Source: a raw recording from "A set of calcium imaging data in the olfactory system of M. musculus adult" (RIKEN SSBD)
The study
The authors use in vivo two-photon calcium imaging at several stages of the adult mouse olfactory system to compare activity during nasal airflow and during odors at several dilutions.

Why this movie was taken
It is one trial of a concentration series with amyl acetate, ethyl hexanoate and blanks. The mouse is tracheotomized, with artificial sniffing at one cycle per 0.6 s (inferred). GCaMP3 (brighter when calcium rises) reports mitral/tufted cells, inferred to be their dendrites in glomeruli. The odor, amyl acetate 1:900, is inferred from the file label. Stimulus times are not recorded; onset at about 55 s is inferred from sampled trials of the series, and the end is unknown. Both panels show the same 509 x 24 µm strip, 0.66 µm per pixel. Top: gray fluorescence, lightly smoothed. Bottom: dF/F against the mean of 48-53 s, 4 µm blur: black no change, red +30%, yellow +80%, white +150% or more, blue -25%, cyan -50%. The 207 frames are 0.106 s apart, each the mean of 3 scans, covering 48.0-69.8 s of a 73 s recording. Detector offset, motion and bleaching are not corrected.

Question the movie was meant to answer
Does fluorescence in this strip change during the trial and, if so, where, when and in which direction?

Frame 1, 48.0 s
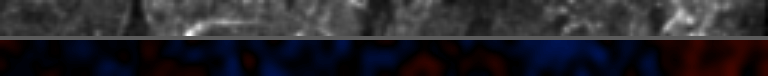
Mitral and tufted cells, the output neurons of the olfactory bulb, are probably at rest here, about 7 s before the inferred odor onset. In the mouse bulb, each of these cells typically sends one apical dendrite into a single glomerulus, where axons of sensory neurons sharing one odorant receptor release glutamate onto its tuft. Local interneurons excite or inhibit the tufts and the sensory terminals, so an odor can raise calcium in some glomeruli and lower it in others.

GCaMP3 fills a fine-textured neuropil, probably dendritic tufts, with a brighter curved process toward one end that may be a thicker dendrite. Dark gaps interrupt it, perhaps vessels or unlabelled cells between glomeruli; the strip is too narrow to outline whole glomeruli.

Artificial sniffing draws air through the nose every 0.6 s, and in other work airflow alone can drive sensory neurons mechanically, so baseline need not mean silence. Calcium departs only weakly from its 48-53 s mean, slightly high at the end opposite the curved process and slightly low next to it. One frame cannot separate sniff-locked or spontaneous activity from noise or tissue motion. The trial asks whether dilute amyl acetate adds a response above this background.

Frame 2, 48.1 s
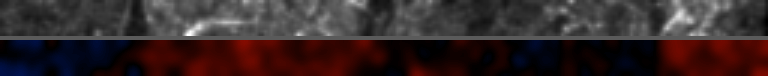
Mitral and tufted dendrites around the curved process may have gained a little calcium together. GCaMP3 there goes from near or just below its 48-53 s mean to about 8% above it within 0.1 s. The rise fills a broad stretch of neuropil that begins near a dark gap and fades near the next one, while the neuropil beyond the first gap dips slightly. The far end, already slightly raised, climbs too, from about 3% to 9%, and the stretch beside it returns to baseline.

A patch bounded this way is what tufts sharing one glomerulus could produce, since they receive common sensory input and are coupled to each other in other work. The opposite change next door argues against a uniform shift in brightness. Airflow-driven input is a possible cause, as odor is not expected for another 7 s, but one step cannot show sniff locking. The texture stays in place sideways, though a small shift in depth could still mimic this, so it is not yet an established event.

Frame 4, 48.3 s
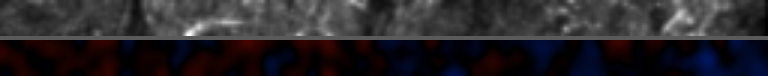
The mitral and tufted dendrites around the curved process do not hold their raised signal. GCaMP3 there is still about 6% up at 48.2 s, then falls to a mix of small values around baseline by 48.3 s. The far end falls earlier and more steadily, ending slightly below its 48-53 s mean, while the neuropil beyond the first gap goes from slightly low to slightly high.

Calcium pumps and interneuron inhibition could end a brief dendritic calcium rise. GCaMP3 is not instant, dimming over roughly 0.2 s in beating heart cells (PMC4630588), so a fall completed in 0.1-0.2 s is quick but small enough not to rule calcium out. A small pulse-driven or breathing-driven shift in depth remains an alternative, although the texture holds its place sideways. Airflow-locked input would have to recur near every 0.6 s to be convincing.

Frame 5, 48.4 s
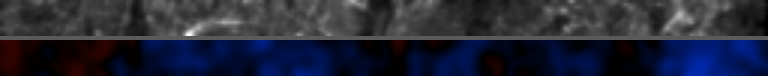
Mitral and tufted dendrites dim together over most of the strip, which could be a shared fall in calcium between breaths of air or a small movement of the tissue. GCaMP3 drops to about 6% below its 48-53 s mean around the curved process, slightly less in much of the neuropil beyond the next gap, and about 11% below it at the far end. The neuropil on the other side of the first gap stays slightly raised.

At the far end a bright process dims without moving sideways and in proportion to the neuropil around it, keeping its contrast. That fits less calcium in dendrites still in focus better than a process slipping out of the focal plane, although the speed, about 0.1 s, is fast for GCaMP3. The baseline is an average over several sniffs, so values below it need not mean inhibition. A rise at 48.1-48.2 s and a low now could be one airflow cycle; a return near 48.7-48.8 s would fit that, though artificial sniffing might move the tissue at the same rhythm.

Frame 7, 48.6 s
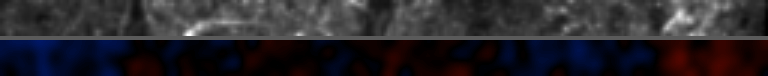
The mitral and tufted dendrites recover from the shared dip, and its timing now hints at the airflow cycle. GCaMP3 around the curved process stays about 7% low until 48.5 s and is back at its 48-53 s mean at 48.6 s. The far end climbs from its low to about 5% above the mean, its bright process and neuropil brightening together in place. The neuropil on the other side of the first gap does the reverse, falling from slightly high to about 4% low.

The far end was also raised at 48.0-48.1 s, and the neuropil beyond the first gap was low at 48.1 s, so both are near their earlier states about one 0.6 s sniff later. Glomeruli can follow airflow at different phases in other work, but tissue rocking with each artificial sniff would also dim one end while brightening the other. One cycle cannot establish rhythm. A rise around the curved process near 48.7-48.8 s would support it without separating calcium from movement.

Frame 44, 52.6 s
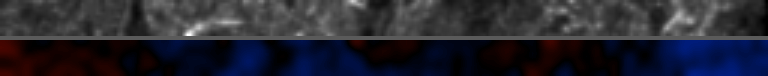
Mitral and tufted dendrites are still in their pre-odor state, fluctuating about the same level with a repeating 0.6 s rhythm. In the latest cycle GCaMP3 at the far end rises first, at 52.2 s. The neuropil around the curved process peaks at 52.3 s, and both are low again by 52.6 s, while the neuropil beyond the first gap runs nearly opposite. Swings stay near 10% either way, about half that beyond the first gap, and the texture and bright processes keep their places, so four seconds brought no lasting calcium change and no obvious bleaching.

The recurrence establishes the airflow rhythm that one cycle could not, and makes random noise unlikely. It does not prove calcium. Glomeruli firing at different sniff phases would produce the fixed order, and the far end dims largely in proportion, with no sideways shift, as it would if its calcium fell. The far end's jump from low to high in about 0.1 s is fast, so some rocking in depth cannot be excluded. An odor response should therefore be judged by a change that outlasts or exceeds this cycle.

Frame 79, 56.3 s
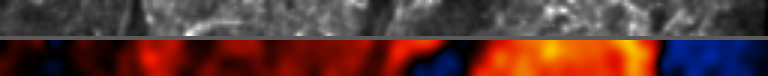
Mitral and tufted dendrites now respond well beyond the airflow rhythm, most strongly in neuropil between the second dark gap and the far end. GCaMP3 there is at baseline at 55.1 s, 17% up at 55.2 s and 67% up at 55.4 s, so input builds within about 0.3 s, in step with the inferred odor onset. Amyl acetate probably activated sensory neurons whose glutamate drives these tufts. The patch peaks again near 80% at 55.8 s, dips to about 50% between these peaks, and is about 45% up at 56.3 s: separate pulses on a raised floor. Rocking cannot explain a signal this large in a patch that barely swung before.

The active patch, about 110 µm long and sharply bounded, fits one large glomerulus or adjoining ones. Dendrites around the curved process respond more weakly, peaking near 25% at 55.9-56.1 s within their earlier bounds, which supports a shared input there. A narrow stretch beside the second gap joins about 0.4 s after the strong patch and reaches about 30%. Neuropil beyond the first gap shows no clear response. The far end no longer rises above baseline within a sniff, swinging from about 0 to 12% below; a blank trial of the series shows a similar small dip at this time, so it need not be odor. A small dim stretch beside the strong patch stays slightly low, possibly weak inhibition.

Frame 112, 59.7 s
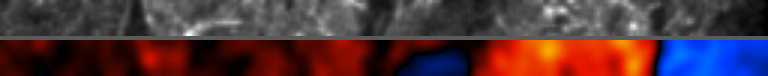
Mitral and tufted dendrites keep responding in the strong patch, while those at the far end have moved into a lasting decrease. GCaMP3 in the strong patch pulses with each sniff, between about 45% and 75% near 56.5 s and between about 40% and 60% by 59.5 s, within the same sharp borders. Sensory input therefore probably continues 4-5 s after onset, with some adaptation.

The far end now cycles between about 15% and 25% below baseline and never recovers to it. The decrease deepened sniff by sniff from about 56.5 s, and its airflow swing has shrunk to roughly half, as if its airflow-driven input had been reduced; rocking would not stop. Interneurons recruited by active glomeruli could be inhibiting these tufts or the sensory terminals. Odor could also have lowered sensory firing; in other work mitral and tufted suppression nearly always accompanies reduced glutamate input (PMC8059884). Bleaching fits poorly because neighbours stay high, and nearby processes keep their outlines.

Dendrites around the curved process have weakened, from sniff peaks near 30% at 56.5 s to about 20%, with troughs near 5%. The narrow stretch beside the second gap fell from about 30% to about 5%, so its drive was briefer. Neuropil beyond the first gap stays within a few percent of baseline on average.

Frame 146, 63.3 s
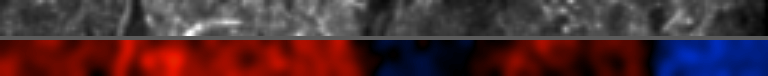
Mitral and tufted dendrites in the strong patch lose most of their odor drive within about a second, while those around the curved process take over as the larger response. GCaMP3 in the strong patch still pulses to about 47% at 61.2 s, then steps down and swings only between about 10% and 20%. Ethyl hexanoate responses in the same series also collapse from about 62 s, so the odor probably ended here, though no offset is recorded.

The curved-process dendrites had sunk to baseline in the trough at 61.7 s. From 62.0 s each sniff lifts them higher, to 24%, 30% and 35%, with troughs near 10%. A rebound as the odor leaves would fit; some mitral and tufted cells signal falls in odor concentration in other work (PMC6397952). Their opposite course argues against bleaching or a uniform brightness drift.

The far end falls to about 25% below baseline at 61.5 s, then recovers, reaching baseline at 63.0-63.1 s before dipping about 15% below it, and its airflow swing widens again. At amyl acetate 1:100 it recovers at the same time while the strong patch stays near 40%, so loss of inhibition from that patch is a poor explanation; an odor effect on its own input fits better. Neuropil beyond the first gap rises to about 18% at 61.5 s and eases to about 6% on sniff average, a small response around the end of odor.

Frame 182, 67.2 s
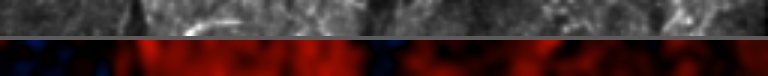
Odor drive has now largely left the strong patch, while mitral and tufted dendrites around the curved process stay active in step with the airflow. Through a full sniff, GCaMP3 in the strong patch is on average within about 10% of baseline, with only one small spot higher. The curved-process dendrites still rise from about 10% to just over 30%, peaking at 66.7 s and falling by 67.0 s. Their floor stays above baseline inside the same borders, so this glomerulus, if it is one, probably still receives input or is slow to clear its calcium.

The far end swings on both sides of baseline again, from about 8% above to 12% below, close to its pre-odor range. This full return, with the airflow swing restored, fits recovery of an airflow-driven input that odor had reduced, though it does not identify how. The far end still peaks about 0.1 s before the curved process, as before odor, so part of both swings is the old airflow rhythm. The neuropil beyond the first gap is back near baseline on average.

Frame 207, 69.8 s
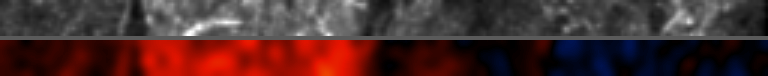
Mitral and tufted dendrites around the curved process remain the only ones clearly above their pre-odor state as the movie ends. GCaMP3 there falls to about 7% above baseline at 69.5 s and climbs to about 30% by 69.7 s, much as it did near 67 s. Lingering odor input, a rebound after odor, or enhanced airflow-driven input could sustain this. Its fall from 28% to 9% takes about 0.2 s, quick but not beyond GCaMP3 here, since the strong patch dimmed by up to 15 percentage points in 0.1 s between odor pulses.

The strong patch has gone quiet, and its part next to the far end stays about 2-6% below baseline through a full sniff. Inhibition outlasting the odor or weaker airflow input could produce this undershoot, but a blank trial drifts by a similar amount, so it may be no response at all.

The far end again swings on both sides of baseline, from about 13% below to 11% above, so its earlier lasting decrease has lifted. The neuropil beyond the first gap keeps its opposing rhythm, with no large sustained response.

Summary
Mitral and tufted cells read out glomeruli, where their dendrites receive glutamate from sensory neurons and inhibition from local interneurons. From 48 to 55 s these dendrites fluctuated up to about 10% around baseline, in step with the 0.6 s artificial sniff. The fixed order between regions, proportional dimming and absence of sideways shift favour airflow-driven calcium, though some tissue rocking is not excluded. The strong patch rose over about 0.3 s from 55.2 s, consistent with dilute amyl acetate reaching its sensory neurons. It pulsed near 55.4, 55.8, 56.5, 57.1 and 57.6 s, and then once per sniff, on a raised floor. GCaMP3 there peaked near 80% above baseline, declined slowly, stepped down between about 61.3 and 62.2 s, and was near baseline by 67 s. The dendrites around the curved process rose to 25-30% at 56-56.6 s, weakened until a trough at baseline at 61.7 s, then climbed again from 62.0 s and still reached about 30% at 69.7 s. The far end sank to 15-25% below baseline by 59-61.5 s and recovered from about 62 s.

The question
Yes, fluorescence changes, and the movie answers this clearly for the increases and well for the far-end decrease. The strong patch rises from 55.2 s, stays high until about 61.3 s and then fades. A narrow stretch beside the second gap rises from 55.6 s and is nearly gone by 59 s. Neuropil around the curved process rises at onset, weakens, and rises again from 62.0 s to the end. The far end falls and recovers with the trial, and its sniff swing halves meanwhile. Neuropil beyond the first gap shows only a small rise, to 18% at 61.5 s. A blank trial of the series has the same sniff rhythm, with sniff averages staying within about 7% of baseline, and the amyl acetate 1:100 trial repeats the strong patch, the curved-process rise near 62 s and the far-end decrease. This supports odor as the cause, although stimulus times are not recorded. The detector offset is not subtracted, so true percentages are probably larger.

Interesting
1. The curved-process dendrites respond at both ends of the odor, with a second rise within about 0.5 s of the strong patch stepping down. In the 1:100 trial this rise comes at the same time although the strong patch stays near 40%, so it follows the probable end of odor rather than that patch's silence. Some mitral and tufted cells signal falls in concentration in other work (PMC6397952). The timing is clear, the cause is not; recorded valve times, varied odor durations and sensory-terminal imaging would test it.

2. The strong patch pulses with each sniff during odor, most strongly over the first few sniffs. Its swing far exceeds its pre-odor swing, so it is mostly calcium, probably pulsed delivery followed by receptor adaptation or presynaptic inhibition. Changing the sniff rate and co-imaging a calcium-insensitive red protein would measure any rocking that remains.

3. The far end loses both brightness and about half its airflow swing during odor, in this and the 1:100 trial but not in the blank, where only a small early dip appears. This suggests that odor reduces its airflow-driven input. Lateral inhibition from the strong patch is less likely, since the far end recovers at 1:100 while that patch is still active, and in other work suppression of these cells nearly always accompanies reduced glutamate input (PMC8059884). My confidence is moderate; imaging glutamate or sensory terminals there, and blocking GABA receptors locally, would test it.

